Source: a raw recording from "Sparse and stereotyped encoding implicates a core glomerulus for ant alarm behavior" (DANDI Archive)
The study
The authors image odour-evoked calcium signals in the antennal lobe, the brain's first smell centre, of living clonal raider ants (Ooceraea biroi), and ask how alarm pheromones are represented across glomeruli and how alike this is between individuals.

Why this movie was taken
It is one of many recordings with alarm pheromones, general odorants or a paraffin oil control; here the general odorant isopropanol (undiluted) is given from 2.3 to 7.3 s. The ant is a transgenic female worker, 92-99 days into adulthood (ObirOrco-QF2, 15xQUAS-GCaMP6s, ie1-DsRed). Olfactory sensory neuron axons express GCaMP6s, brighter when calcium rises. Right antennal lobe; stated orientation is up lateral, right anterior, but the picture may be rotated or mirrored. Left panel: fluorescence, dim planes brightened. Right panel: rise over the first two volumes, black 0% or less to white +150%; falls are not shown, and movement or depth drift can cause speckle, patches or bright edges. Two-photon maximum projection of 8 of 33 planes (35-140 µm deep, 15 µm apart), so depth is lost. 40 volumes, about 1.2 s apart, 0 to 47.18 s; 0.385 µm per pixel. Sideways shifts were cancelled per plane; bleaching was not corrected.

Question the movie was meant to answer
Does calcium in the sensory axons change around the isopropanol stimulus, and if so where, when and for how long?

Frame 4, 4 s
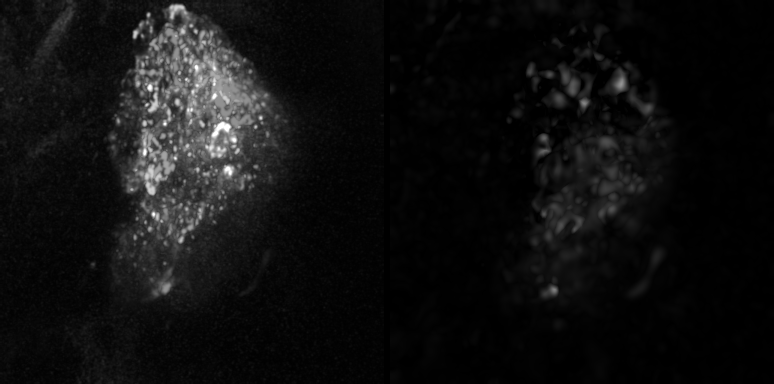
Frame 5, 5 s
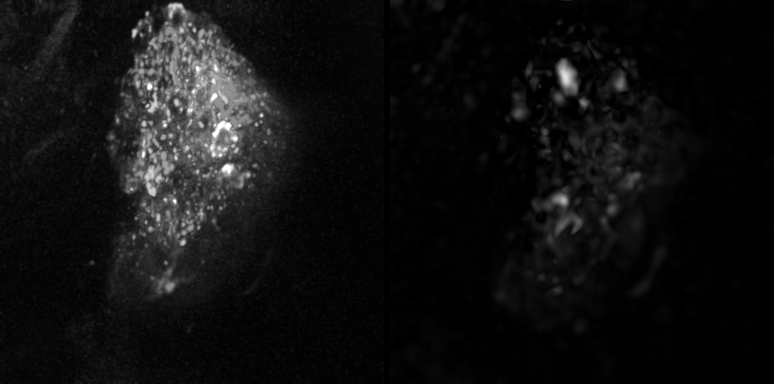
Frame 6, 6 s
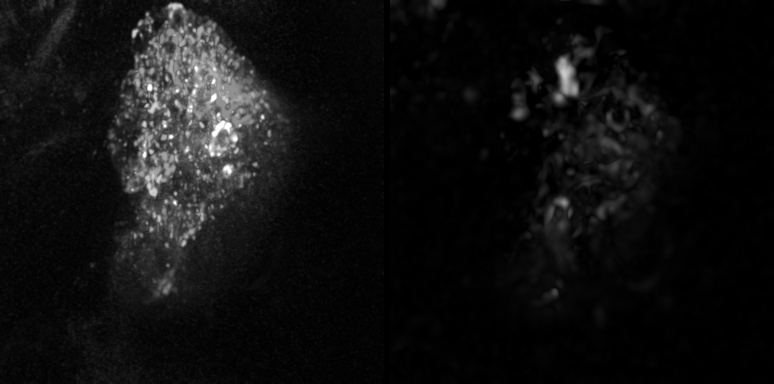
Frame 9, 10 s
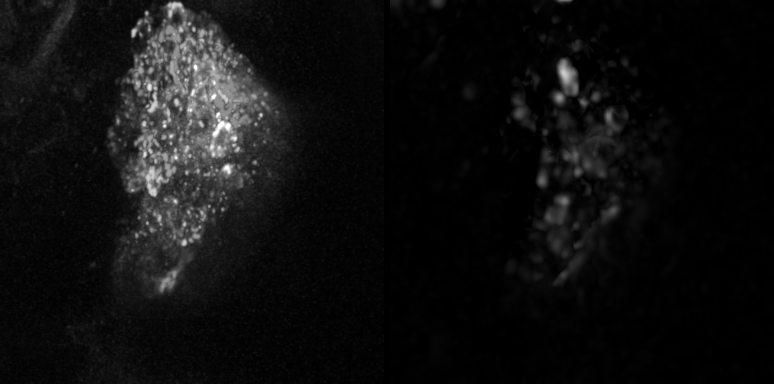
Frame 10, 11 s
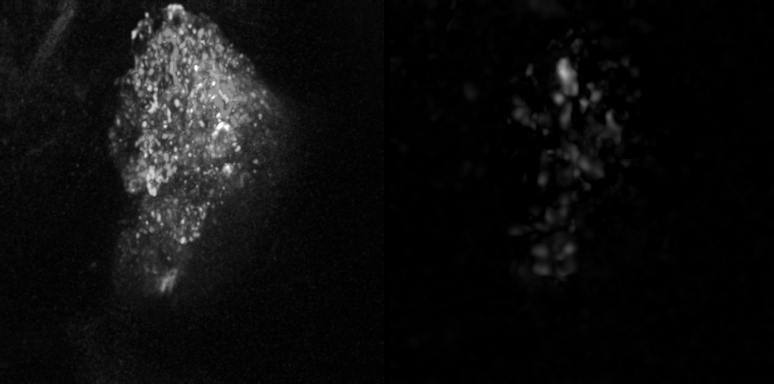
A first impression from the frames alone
One dominant input channel decays over tens of seconds after a 5 s isopropanol pulse. The frames show this territory rising within one to two volumes of odour onset, plateauing to about 8.5 s, then fading in place until about 41 s while surrounding shapes switch on and off. GCaMP6s unbinding is known to be much faster than this. The slow fall therefore suggests lingering undiluted odour, persistent receptor-neuron firing, or slow presynaptic calcium clearance (inference). Depth shifts and bleaching distort the exact curve. A 9 s time constant from one trial is only a description, not a mechanism.

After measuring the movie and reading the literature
Ant smell input fades slowly after alcohol puff
In one ant, after a 5-second puff of rubbing alcohol, one small patch of the brain's first smell centre brightened most and then faded over roughly ten to thirty seconds, but two weaker patches faded at a similar rate, and nothing here tells leftover odour from continued nerve firing or slow calcium clearing.

The tests that would decide the cause could not be run: there was no paraffin oil, dilution, repeat, odour measurement or full stack. What follows is one recording, with two other isopropanol ants for comparison.

Sensory axons carry smell signals into glomeruli of the ant's antennal lobe. Here a 5 s puff of undiluted isopropanol lit an elongated patch, 18 by 9 µm, near the tapered end of the lobe. It rose within two volumes, stayed at 75-77% from 6.0 to 8.5 s and then fell, to 13% at 21.8 s and almost zero at the end. It was the brightest spot in 15 of 16 frames from 5 to 20, but in none of the 20 frames after that. Moving the same mask elsewhere gave at most 25.6% in the early frames. 

The slow fall is real in kind but not in exact size. The rise display gives about 10 s, the fluorescence panel 15 or 26 s depending on the reference, and a bleaching correction 25 s or 7.6 s plus a remainder. Uncorrected fluorescence is back at its starting level by frame 17. Rebounds at frames 20-21 and 30 mark movement, and the tip of the patch fades more slowly than its middle. The projection takes the largest rise among 8 of 33 planes, hides falls and uses a fixed two-volume baseline. It could merge neighbouring glomeruli and distort the decay; it is unlikely to have produced the whole response, which appears in both panels.

The patch is not special in its timing. Of six other patches in this movie, two fall with constants of 9.4 and 10.3 s, one with 2.3 s, and three do not fit. In another isopropanol ant a patch gave 10.5 s; in the third, 6.5 s in one of five patches. None of those two ants showed one dominant patch, and matching glomeruli between movies failed. Other odours in the same ant also gave long responses, some clipped by the display.

The similar constants suggest a shared drive, such as lingering odour or sustained firing, or a shared calcium or indicator property (inference). The movie does not separate these. In flies, strong pulses prolong sensory firing, with lingering odour left open, and slow responses do not simply follow odour clearance.

The source paper was not available. The nearest paper opened, PMC11265976, plots isopropanol time courses in the same preparation and sums the tail. What remains new is a description of one ant's decay, of low interest.

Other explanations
1. Movement or depth drift makes the whole patch: about 0.05. For: rebounds at frames 20-21 and 30, 8 of 33 planes. Against: a check null, both panels. Drift, bleaching and projection changing the decay constant substantially: about 0.8 (9.5 to 25.7 s by method).
2. Air or solvent response: about 0.05, untested; no paraffin oil movie. Sister paper describes continuous total flow, which argues against but does not test it.
3. Slow presynaptic calcium clearance or indicator behaviour common to the axons: about 0.3. For: similar tau in three patches. Against: one patch at 2.3 s, tau 6.5 s in another ant.
4. Two neighbouring glomeruli merged by projection: about 0.4, compatible with the others. For: tip 15 s, middle 8.6 s, shrinking area.

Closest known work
Nearest: PMC11265976 (opened). Same species, line, indicator, axons and 5 s pulse; isopropanol at 48% evokes very broad responses in young ants that decline with age; time series plotted. Differs: two-week and two-month ants, diluted isopropanol, no decay constant in passages read. Left as new: a fitted decay in one three-month ant with undiluted isopropanol, which is descriptive.
PMC5696509 (opened): slow fly OSN calcium not back to baseline within 15 s after 1 s pulses, not simply following the odour detector.
PMC4994068 (opened): strong pulses prolong fly OSN firing and presynaptic calcium; lingering odour or cell cascade left open.
PMC5960692 (opened): prolonged post-odour calcium in fly ORN axons.
PMC6581506 (opened): fly terminal calcium sustained during stimulation while firing adapts.
PMC2841603 (opened): ant projection neurons, slow return over several seconds after 1 s.
PMC13733831 (abstract only): developmental activity, not this.

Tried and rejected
Rejected by measurement: display saturation in the patch (maximum 227 of 255) and sideways drift as sole cause (<=0.4 px). Not supported: a decay special to this patch (two others similar); dominance throughout (lost after frame 20); one exact time constant (9.5-25.7 s). My first draft used different half-fall times in a check as evidence against a shared cause; withdrawn, because several of those spots lie within the same patch and a check shows similar constants in separate patches. Uninformative: matching glomeruli across movies (scores 0.20-0.34; positive control 0.90), and the same pixel coordinates in unregistered lobes.

